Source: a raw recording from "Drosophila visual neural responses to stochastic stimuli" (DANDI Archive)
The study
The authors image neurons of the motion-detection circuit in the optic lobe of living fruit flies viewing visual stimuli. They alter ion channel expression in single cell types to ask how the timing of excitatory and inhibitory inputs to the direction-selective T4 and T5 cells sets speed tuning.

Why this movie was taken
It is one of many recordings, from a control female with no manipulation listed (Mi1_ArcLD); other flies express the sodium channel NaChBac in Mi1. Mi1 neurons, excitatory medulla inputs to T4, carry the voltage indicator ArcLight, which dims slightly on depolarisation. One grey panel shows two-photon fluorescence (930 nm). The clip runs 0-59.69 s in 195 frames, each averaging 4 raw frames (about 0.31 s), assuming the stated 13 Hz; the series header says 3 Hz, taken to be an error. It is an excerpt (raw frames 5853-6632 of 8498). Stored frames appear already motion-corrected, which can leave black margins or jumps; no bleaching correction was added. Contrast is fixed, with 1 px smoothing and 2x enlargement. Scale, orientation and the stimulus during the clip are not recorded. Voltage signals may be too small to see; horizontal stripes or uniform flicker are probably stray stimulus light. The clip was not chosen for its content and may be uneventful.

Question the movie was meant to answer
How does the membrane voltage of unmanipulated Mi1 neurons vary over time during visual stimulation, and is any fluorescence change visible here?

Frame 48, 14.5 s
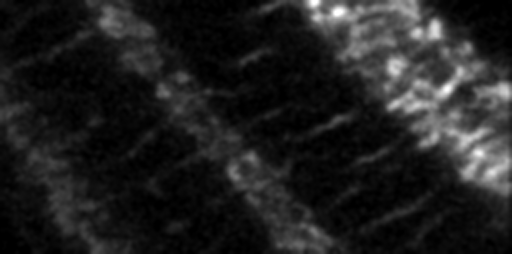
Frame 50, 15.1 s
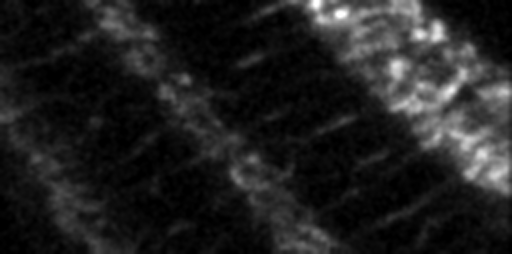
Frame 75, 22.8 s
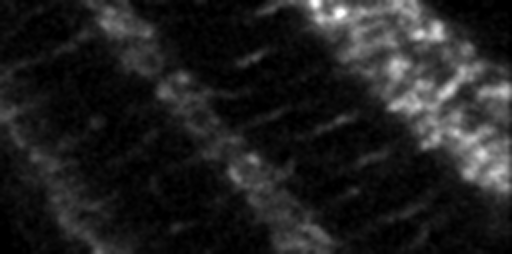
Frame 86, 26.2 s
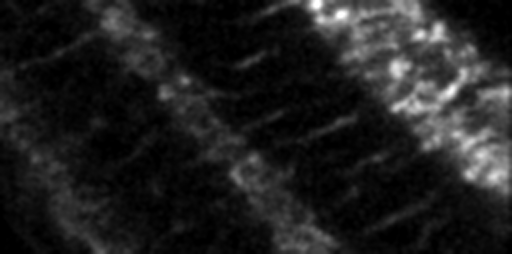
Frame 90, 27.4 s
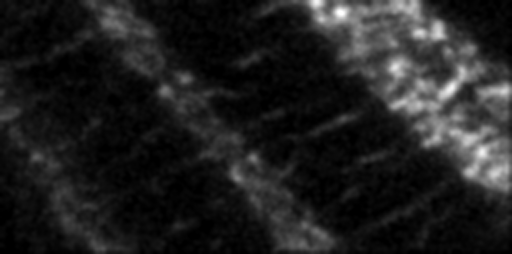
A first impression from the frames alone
An Mi1 arbor, its axon and its outer-band patch lose up to a third of their ArcLight signal together over about 14 s, then recover. Seen: the signal falls from about 14 s to about 31% (M5 arbor), a third (axon) and 21% (outer-band patch) below start near 27-29 s, and returns by about 43-45 s. Outlines persist, and a neighbouring axon crossing the same gap keeps its brightness. Known: depolarisation dims ArcLight, but graded Mi1 responses are expected to change it by a few percent and quickly. Inferred: the shared time course of three linked compartments suggests one cell. Causes could be a slow depolarisation plateau, intracellular acidification (the fluorophore is pH-sensitive), local distortion, or something shading this light path. Two other control flies showed no comparable event, so it is not a routine feature.

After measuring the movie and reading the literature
Single fly visual neurons dim slowly, then recover
In 2 of 6 flies filmed, single columns of one visual cell type (four sites in all) were seen to be a tenth to a third dimmer for several seconds to half a minute and then recover while neighbouring columns changed little; the cause is untested, but the slowness and size fit a chemical change inside the cell, such as acidification, better than voltage alone.

What failed or could not be run comes first. I earlier read the dimming as creeping along the cell. A segment-by-segment test went against that: in one column the axon stretch nearest M5 leads where it should lag, another patch runs the opposite way, and recovery in the main event is not reliably delayed. No pH measurement, red marker, z-stack or stimulus log exists here, so the cause is untested.

What is seen is solid. Mi1 neurons run straight through the medulla, one per column. Here one column darkens, M5 arbor to axon to outer-band patch, while its neighbours change by 7% or less. The arbor loses about 24% (34% in its core), the axon 36%, the patch 21%; all recover by about 45 s. Each part is its normal picture multiplied by about 0.75, without detectable extra shift. Averaging, smoothing, display scaling and registration cannot make such a shape.

It is not unique. Four dimming sites occur in 2 of 6 movies, three of them spanning linked compartments. Two more are in this clip: a patch down by a third at 39 s and a second column at about 45 s, shallower and with more movement. A second control fly opens with one dim column recovering. Two of the other movies are too poor to count as negatives.

The parts are not in step as they fall. The outer patch of the main column falls 4.3 s after M5 (0 of 171 injected controls; unregistered frames agree), although axon and M5 fall together. In the second column M5 trails the bright-band patch by 2.8 s (0 of 244), and in the other fly M5 recovers 6 s after the axon (0 of 228). Overlapping processes of other cells could contribute. At clip start the second column's M5 hardly dimmed while its axon did, which weakens a simple whole-cell account.

Voltage alone would need roughly 70-100 mV held for seconds, given at most -34% per 100 mV, and should not leave arbors seconds apart. The fluorophore family also senses pH, with pKa near 7.1, so 0.2-0.3 units would suffice (my calculation). Nearest known is activity-driven acidification in fly larval terminals, 0.1 unit with 11 s recovery (PMC4282566). What is left as new is isolated, larger, single-column events in adult Mi1. I put acidification at about 45%; other intracellular changes remain open.

The source paper could not be opened; its abstract does not mention this. A pH-insensitive red marker and voltage-dead ArcLight in Mi1 would decide.

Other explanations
1. Depolarisation plateau as the whole signal (about 18%). For: right sign, single-column restriction, M5 and axon of A fall together within 0.6 s. Against: two-photon ArcLight gives at most -34% for 100 mV with time constants under about 0.2 s, so 23-36% needs roughly 70-100 mV; the outer patch falls 4.3 s late. Voltage could still trigger or add to the change.
2. Another cell-intrinsic change: chloride, calcium, volume, or fluorophore quenching (about 25%). For: same spatial form. Against: outlines unchanged in A; a purely laser-driven state should reach all columns. Not excluded.
3. Local z-shift or deformation (about 8% overall; least likely for A, more for C). Against for A: one-factor scaling, negligible local shift, neighbours nearly unchanged. For C: shifts up to 0.5 px. No z-stack or red marker, so it cannot be closed.
4. Shading, stray light, bleaching (about 3%). Gaps and neighbours do not follow and brightness returns.
5. Processing or noise (about 1%). Averaging four raw frames (0.31 s), 1 px smoothing and 8-bit display cannot create a column-shaped dip of tens of seconds; the gamma was undone; my smoothing was identical for all parts; unregistered frames give the same lags. The excerpt truncates the rec_15982366 event and C's first dip, and hides how often events occur.

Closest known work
PMC4282566 (opened), nearest: evoked acidification in fly larval motor terminals, about 0.1 unit, time constants 1.25 s fall and 11 s recovery. Same: slow reversible pH fall in fly neurons. Left as new: isolated single-column dimming in the adult medulla, larger and slower to fall, seen with ArcLight, trigger unknown.
PMC4603945 (opened, abstract passages): in plant roots, eATP-triggered ArcLight dimming most likely reflects pH. Same: indicator confound. Differs: organism and trigger.
PMC4242678 (opened): pKa about 7.1, voltage kinetics and size in HEK cells; argues that the ordinary voltage response is not a pH signal.
PMC8891015 (opened): patch recordings of Mi1; passages read mention no slow plateau.
PMC13211874 (opened): Mi1 calcium gives a transient then plateau to full-field light; not isolated single-cell events.
PMC5557843 (abstract only): another voltage indicator with a pH-sensitive fluorophore.

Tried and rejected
Ordered travel from bright to dim band (my earlier reading): rejected on a check. In C the axon stretch nearest M5 leads the patch by 2.5 s while the middle lags it by 3.1 s; in A the left axon half leads the right by 1.2 s, the patch shows no gradient inside it, and axon and M5 fall together; in B the inner part leads the outer by 0.9 s, the opposite direction; A's recovery lag is within the control range.
A fully shared time course (first reader): rejected for the fall of A's outer patch, kept for M5 and axon.
B as the far end of A: unsupported, as no right-gap axon shares its time course. Whether A dims in the bright band is therefore unseen.
Fast shared fluctuations between compartments: none (-0.01 to 0.09).
'Absent in other controls': wrong. The automatic blob scan was too motion-sensitive to count events in rec_15983125 and rec_15982546.
Literature searches for slow single-neuron metabolic, pH or spreading events in the fly optic lobe: no match.
Not runnable: pH sensor, red marker, voltage-dead ArcLight, z-stack, stimulus alignment, full 8498 frames.

